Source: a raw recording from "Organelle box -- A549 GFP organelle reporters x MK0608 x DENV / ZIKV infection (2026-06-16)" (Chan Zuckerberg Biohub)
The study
Live human A549 lung adenocarcinoma cells carry a GFP organelle marker and an mCherry virus reporter. Wells combine dengue, Zika or no infection with MK-0608, an inhibitor of viral genome replication, or its solvent DMSO. With this marker, the wells listed are uninfected or dengue-infected, each with DMSO or 30 µM MK-0608.

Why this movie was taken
It is one of 16 fields of well C1, dengue virus with DMSO (no antiviral), filmed as part of a systematic collection and not chosen for what it shows. Top left: GFP-SEC61B, endoplasmic reticulum (maximum projection, possibly not the cells' whole depth). Top right: label-free phase, one plane. Bottom left: mCherry pAL40, the dengue infection sensor; from general knowledge, such sensors are anchored in the endoplasmic reticulum and enter the nucleus if cut by the viral protease. Bottom right: merge, GFP green, mCherry magenta. Spinning-disk confocal, 0.353 µm per pixel. Four frames, at 0, 6, 12 and 18 h after the first; filming began a few hours after virus was added (exact delay and dose not given). Cells can move, divide or detach unseen between frames. Gamma is 0.7, contrast is fixed and the brightest parts can saturate; bleaching, drift and focus are uncorrected.

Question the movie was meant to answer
In dengue-infected cells without antiviral, do the endoplasmic reticulum marker, the sensor's location and the cells' appearance change over 18 h, and in which cells?

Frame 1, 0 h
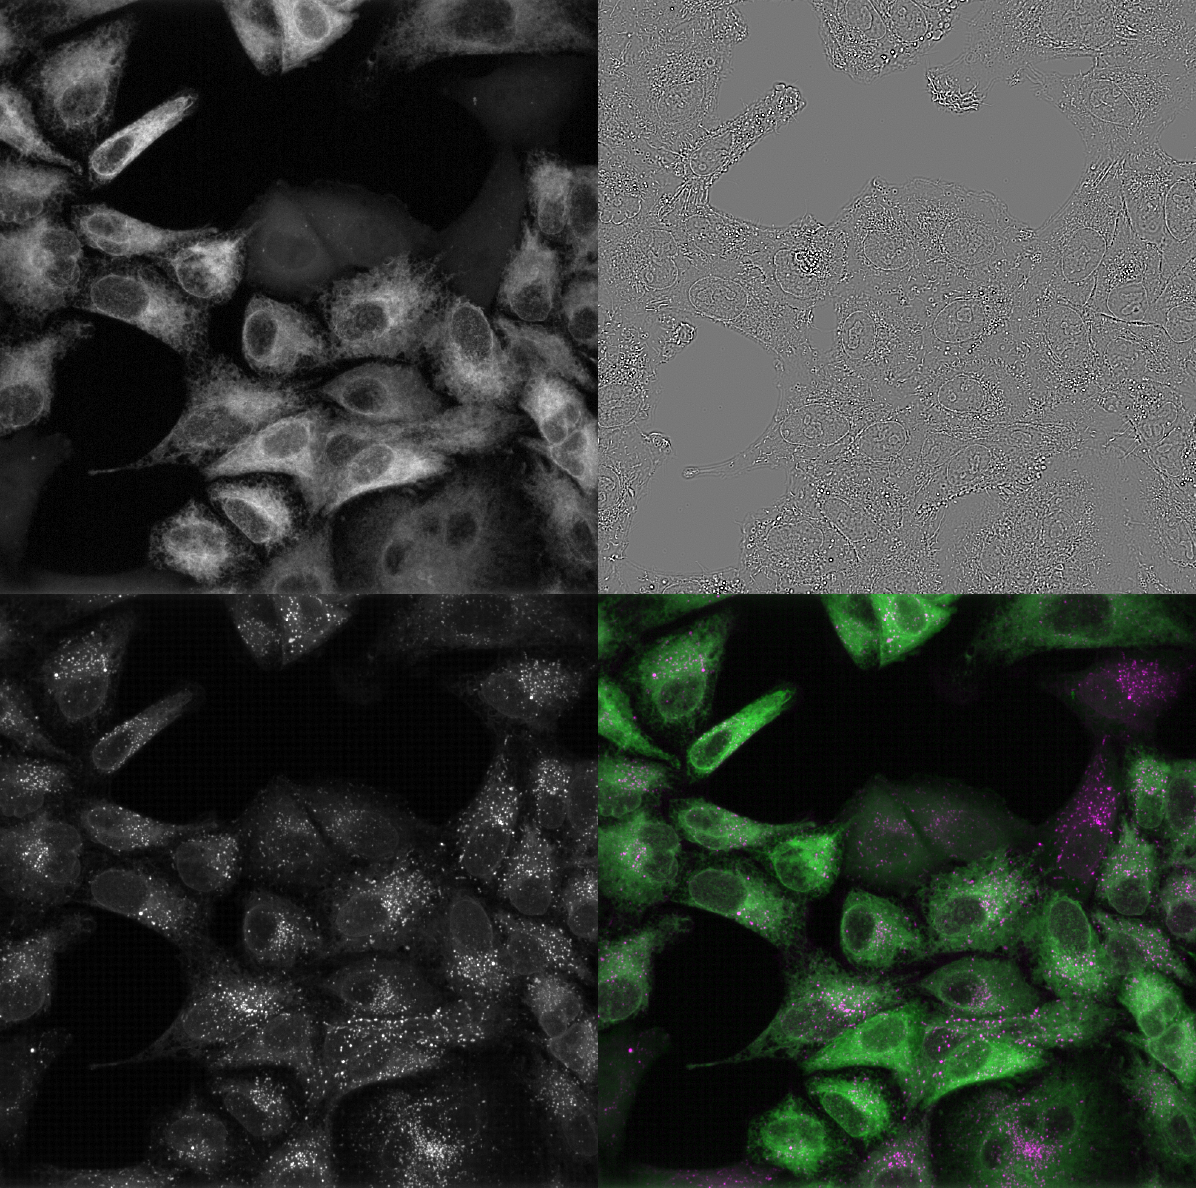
These A549 lung epithelial cells contain the organelle dengue needs: the endoplasmic reticulum. SEC61B belongs to the translocon, which feeds new proteins into the ER, and GFP-SEC61B traces that network and the continuous nuclear envelope. In other work, dengue RNA is translated at the ER into a polyprotein that the viral NS2B-NS3 protease and host enzymes cut, and ER membranes are then remodelled into replication sites. The mCherry sensor, if it is the usual ER-anchored type, would release its reporter to the nucleus once that protease is active. With only DMSO present, nothing blocks replication.

At this point no cell shows clear evidence of sensor cleavage. Nuclei remain dim in mCherry, while the sensor forms a faint cytoplasmic and nuclear-rim haze plus many puncta, often clustered beside the nucleus. The puncta are probably lysosomes or aggregates holding turned-over reporter, since mCherry resists degradation; they need not mean infection. The ER looks largely ordinary, with lacy peripheral networks and denser perinuclear sheets. GFP varies widely, and a few cells with very little still carry sensor, so this probably reflects uneven transgene expression. Most cells are flat and spread, with visible nucleoli and open gaps between groups. Early infection could already be present, below what the sensor reveals.

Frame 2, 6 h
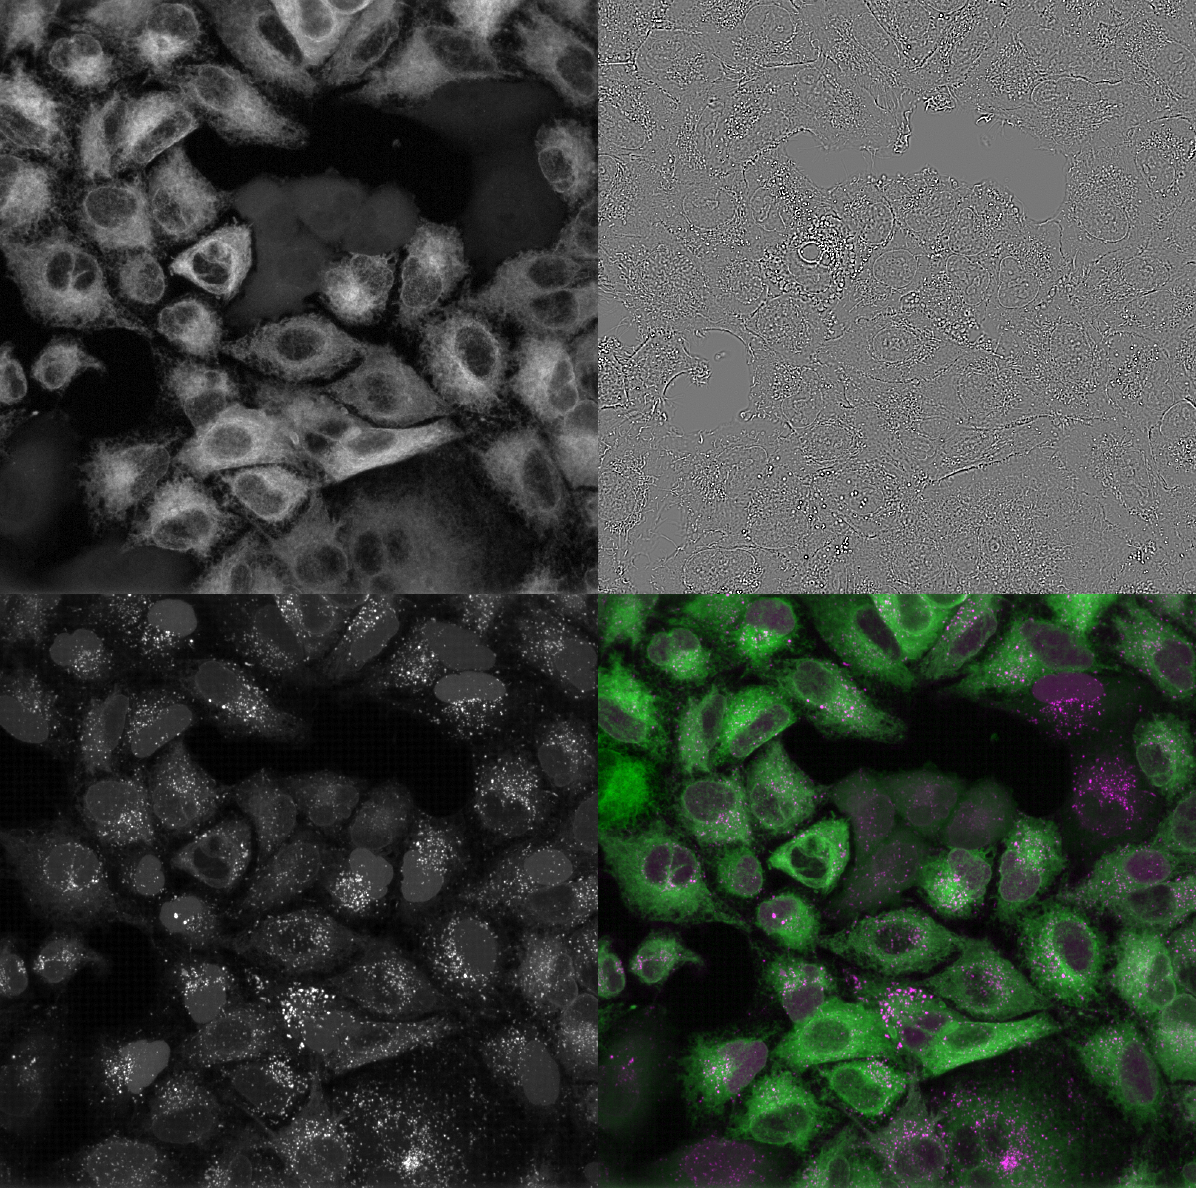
Dengue protease now appears active in many of these cells. Their interphase nuclei have filled evenly with mCherry, as expected if NS2B-NS3 has cut the sensor from the ER and its reporter has been imported. GFP-SEC61B shows no matching nuclear rise, which argues against simple bleed-through or cell thickening. Protease activity also implies that viral polyprotein has been translated, although this reporter does not measure RNA replication.

The response is uneven. One GFP-poor cell beside the gap has a strongly labelled nucleus while its similarly GFP-poor neighbour's stays dim, so ER-marker level does not explain the difference; entry time, viral load or sensor level might. Puncta persist in nucleus-positive cells, supporting the view that they are a separate reporter pool.

The ER remains mostly reticular. Some nucleus-positive cells have dense ER packed against an indented nucleus, perhaps early remodelling, but similar perinuclear density existed before. Cells have also crowded into the gaps, and the GFP-dim pair is now a larger cluster, probably through division, so infection has not stopped growth across the field.

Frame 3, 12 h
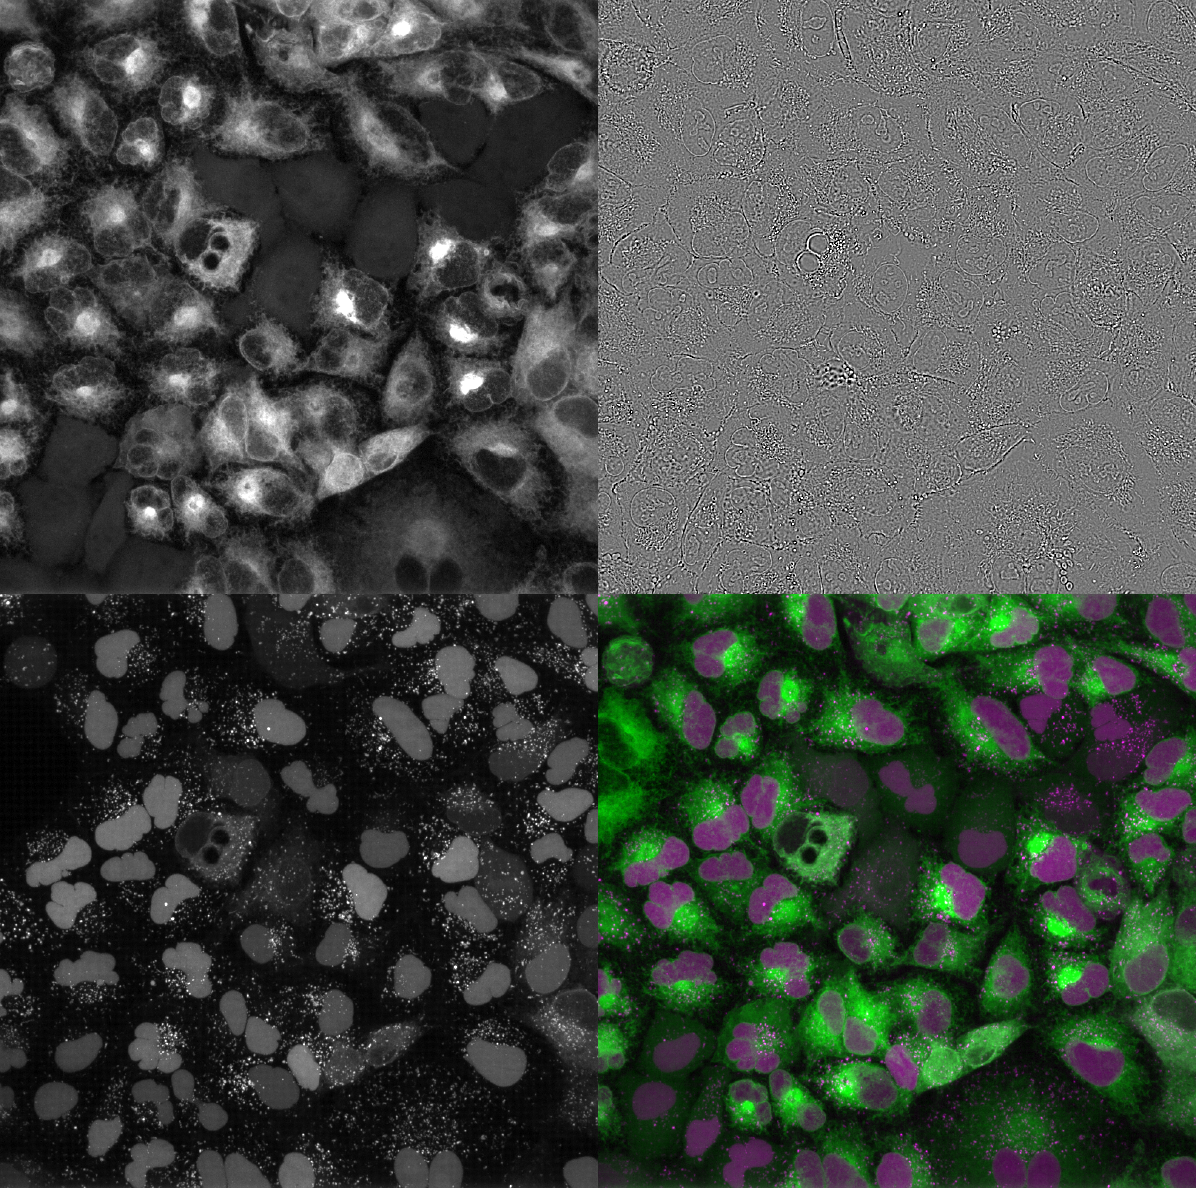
Infection has moved from protease activity to wholesale reorganisation of the ER. Most nuclei are now strongly mCherry-filled, and in these cells the cytoplasmic haze and nuclear rim have largely vanished, leaving puncta. The ER-anchored sensor has thus been nearly emptied into the nucleus, as expected from continuing cleavage and from infections that became detectable later. In many of these cells GFP-SEC61B has gathered into one dense mass beside the nucleus while the peripheral network has thinned, and the nucleus is often indented or lobed around it. In other work, flaviviruses gather ER into perinuclear replication compartments (PMC10754076), so this is probably that compartment, though SEC61B cannot identify replication sites. Because a good number of nuclei were positive at 6 h with reticular ER, the dense mass follows detectable cleavage.

Cells that still hold sensor outside the nucleus, such as the adjoining pair near the large multinucleate cell and the vacuolated cell, keep more evenly spread ER, linking condensation to infection. The multinucleate cell fits only partly: its nuclei are positive, and its ER shows just a soft round gathering beside them. Some GFP-poor cells have lobed nuclei, so marker overexpression is not required, but a few nuclei were already scalloped at 0 h. Two rounded cells, one with a dark central plate, hold mCherry throughout; they are probably in mitosis, with freed reporter released as the envelope opened. The vacuoles began earlier and need not be viral. Cells have filled nearly all gaps, without widespread detachment.

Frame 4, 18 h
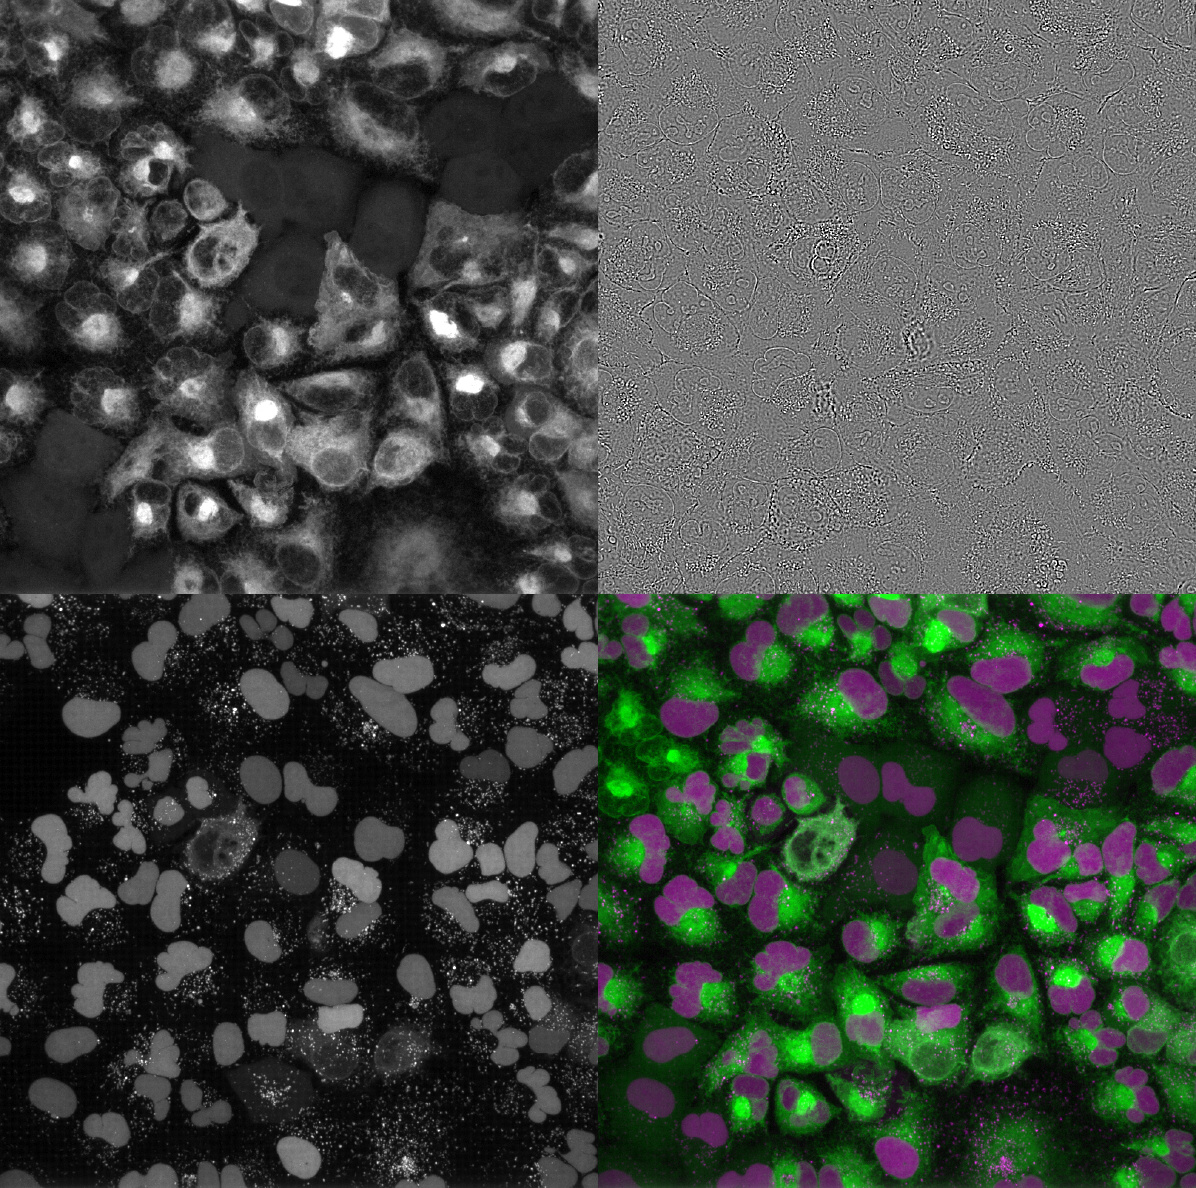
Infection is now reaching cells that had lagged, and ER condensation has spread to more of the layer. Two GFP-poor cells whose nuclei barely exceeded their cytoplasm in mCherry at 12 h now have filled nuclei and emptied cytoplasm, so protease activity crossed the detection threshold later there, through delayed entry, slower replication or spread from neighbours. Compact juxtanuclear SEC61B masses are more numerous, although the brightest were already saturated at 12 h, so further condensation within them cannot be judged. Many nuclei are bent or deeply lobed around a mass, as if pressed by it, although cytoskeletal rearrangement could contribute; lobed nuclei are not clearly more frequent than at 12 h.

The vacuolated cell and the adjoining pair still keep sensor outside the nucleus and ER spread out, which strengthens the link. Several left-edge cells have condensed ER and lobed nuclei with almost no mCherry anywhere, not even puncta. They probably express little sensor and may be infected unseen.

Beside the vacuolated cell, two small neighbouring cells have compact, strongly labelled nuclei and leftover mCherry in their cytoplasm. They are probably new daughters re-importing freed reporter, which would mean that cells with active protease can still divide.

The layer stays largely attached, so remodelling precedes any widespread cell loss. This field alone cannot show that the remodelling depends on viral RNA replication.

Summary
Dengue translates and cleaves its polyprotein at the ER. Assuming the usual sensor design (as in PMC9640912), viral NS2B-NS3 frees an ER-anchored mCherry reporter that then enters the nucleus, while GFP-SEC61B shows the ER itself. At 0 h the sensor lay in cytoplasmic haze, nuclear rims and puncta, nuclei were dim and the ER was mostly reticular. By 6 h a minority of nuclei, at least a dozen, held mCherry, implying active protease, yet most ER remained reticular. By 12 h most nuclei were strongly positive and their cytoplasm had lost its haze; many cells had gathered SEC61B into a dense juxtanuclear mass, with thinner peripheral ER and often lobed nuclei. By 18 h late responders had turned positive and masses were more numerous. The vacuolated cell and an adjoining pair kept sensor outside their nuclei and ER spread out. Cells filled the gaps by 12 h, probably through division and migration; some sensor-positive cells probably still divided. The layer stayed largely attached.

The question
Yes, in most cells, but not all at once. Sensor relocation appears at 6 h; ER condensation and nuclear lobing become widespread at 12 h, and masses spread to more cells by 18 h. Cells holding sensor outside the nucleus mostly keep dispersed ER. Exceptions run both ways: the large multinucleate cell had positive nuclei but only a soft ER gathering, and left-edge cells with almost no mCherry had condensed ER at 18 h. GFP-poor cells report the sensor and nuclear shape but little about the ER. One field from each uninfected well showed no convincing sensor-filled nuclei and few or no masses over 18 h, so infection is the likely cause. In two infected MK-0608 fields nuclei filled mainly by 18 h, while masses were few or absent; replication therefore probably drives the timing, though one well per condition and six-hour gaps limit this.

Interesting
First, nuclei become lobed beside the ER mass, and some GFP-poor cells show this too. Deeply indented outlines made up roughly 13–24% of positive nuclei at 12–18 h in two untreated infected fields, against 0–3% at 18 h with MK-0608. Some lobed nuclei also occur at 0 h and in uninfected cells, so infection probably adds to a baseline. In Zika infection the nucleus bends beside the viral compartment (PMC8699624). The mass may press on the nucleus, or centrosomal microtubules, a weakened lamina or faulty mitosis may reshape it. Lamin, tubulin and chromatin imaging every few minutes, with brief nocodazole, would separate these; Zika compartments still form without microtubules, though they fragment (PMC8699624).

Second, condensation follows detectable cleavage by hours, and the MK-0608 fields, with filled nuclei but few masses, show the same order. Viral proteins may need to reach a threshold, or the sensor may simply be more sensitive. I am fairly confident of the order across the population. Faster single-cell tracking, dsRNA and NS3 staining, electron microscopy, and MK-0608 added after nuclear entry would test whether the mass is a replication compartment.

Third, a few cells stay sensor-negative among positive neighbours. They may have escaped entry, be restricting the virus through interferon, or carry a poorly cleaved sensor. The persistence is clear for the vacuolated cell and probable for the pair, the reason unknown. Viral RNA FISH with interferon-stimulated gene staining, and JAK inhibition, would distinguish these.

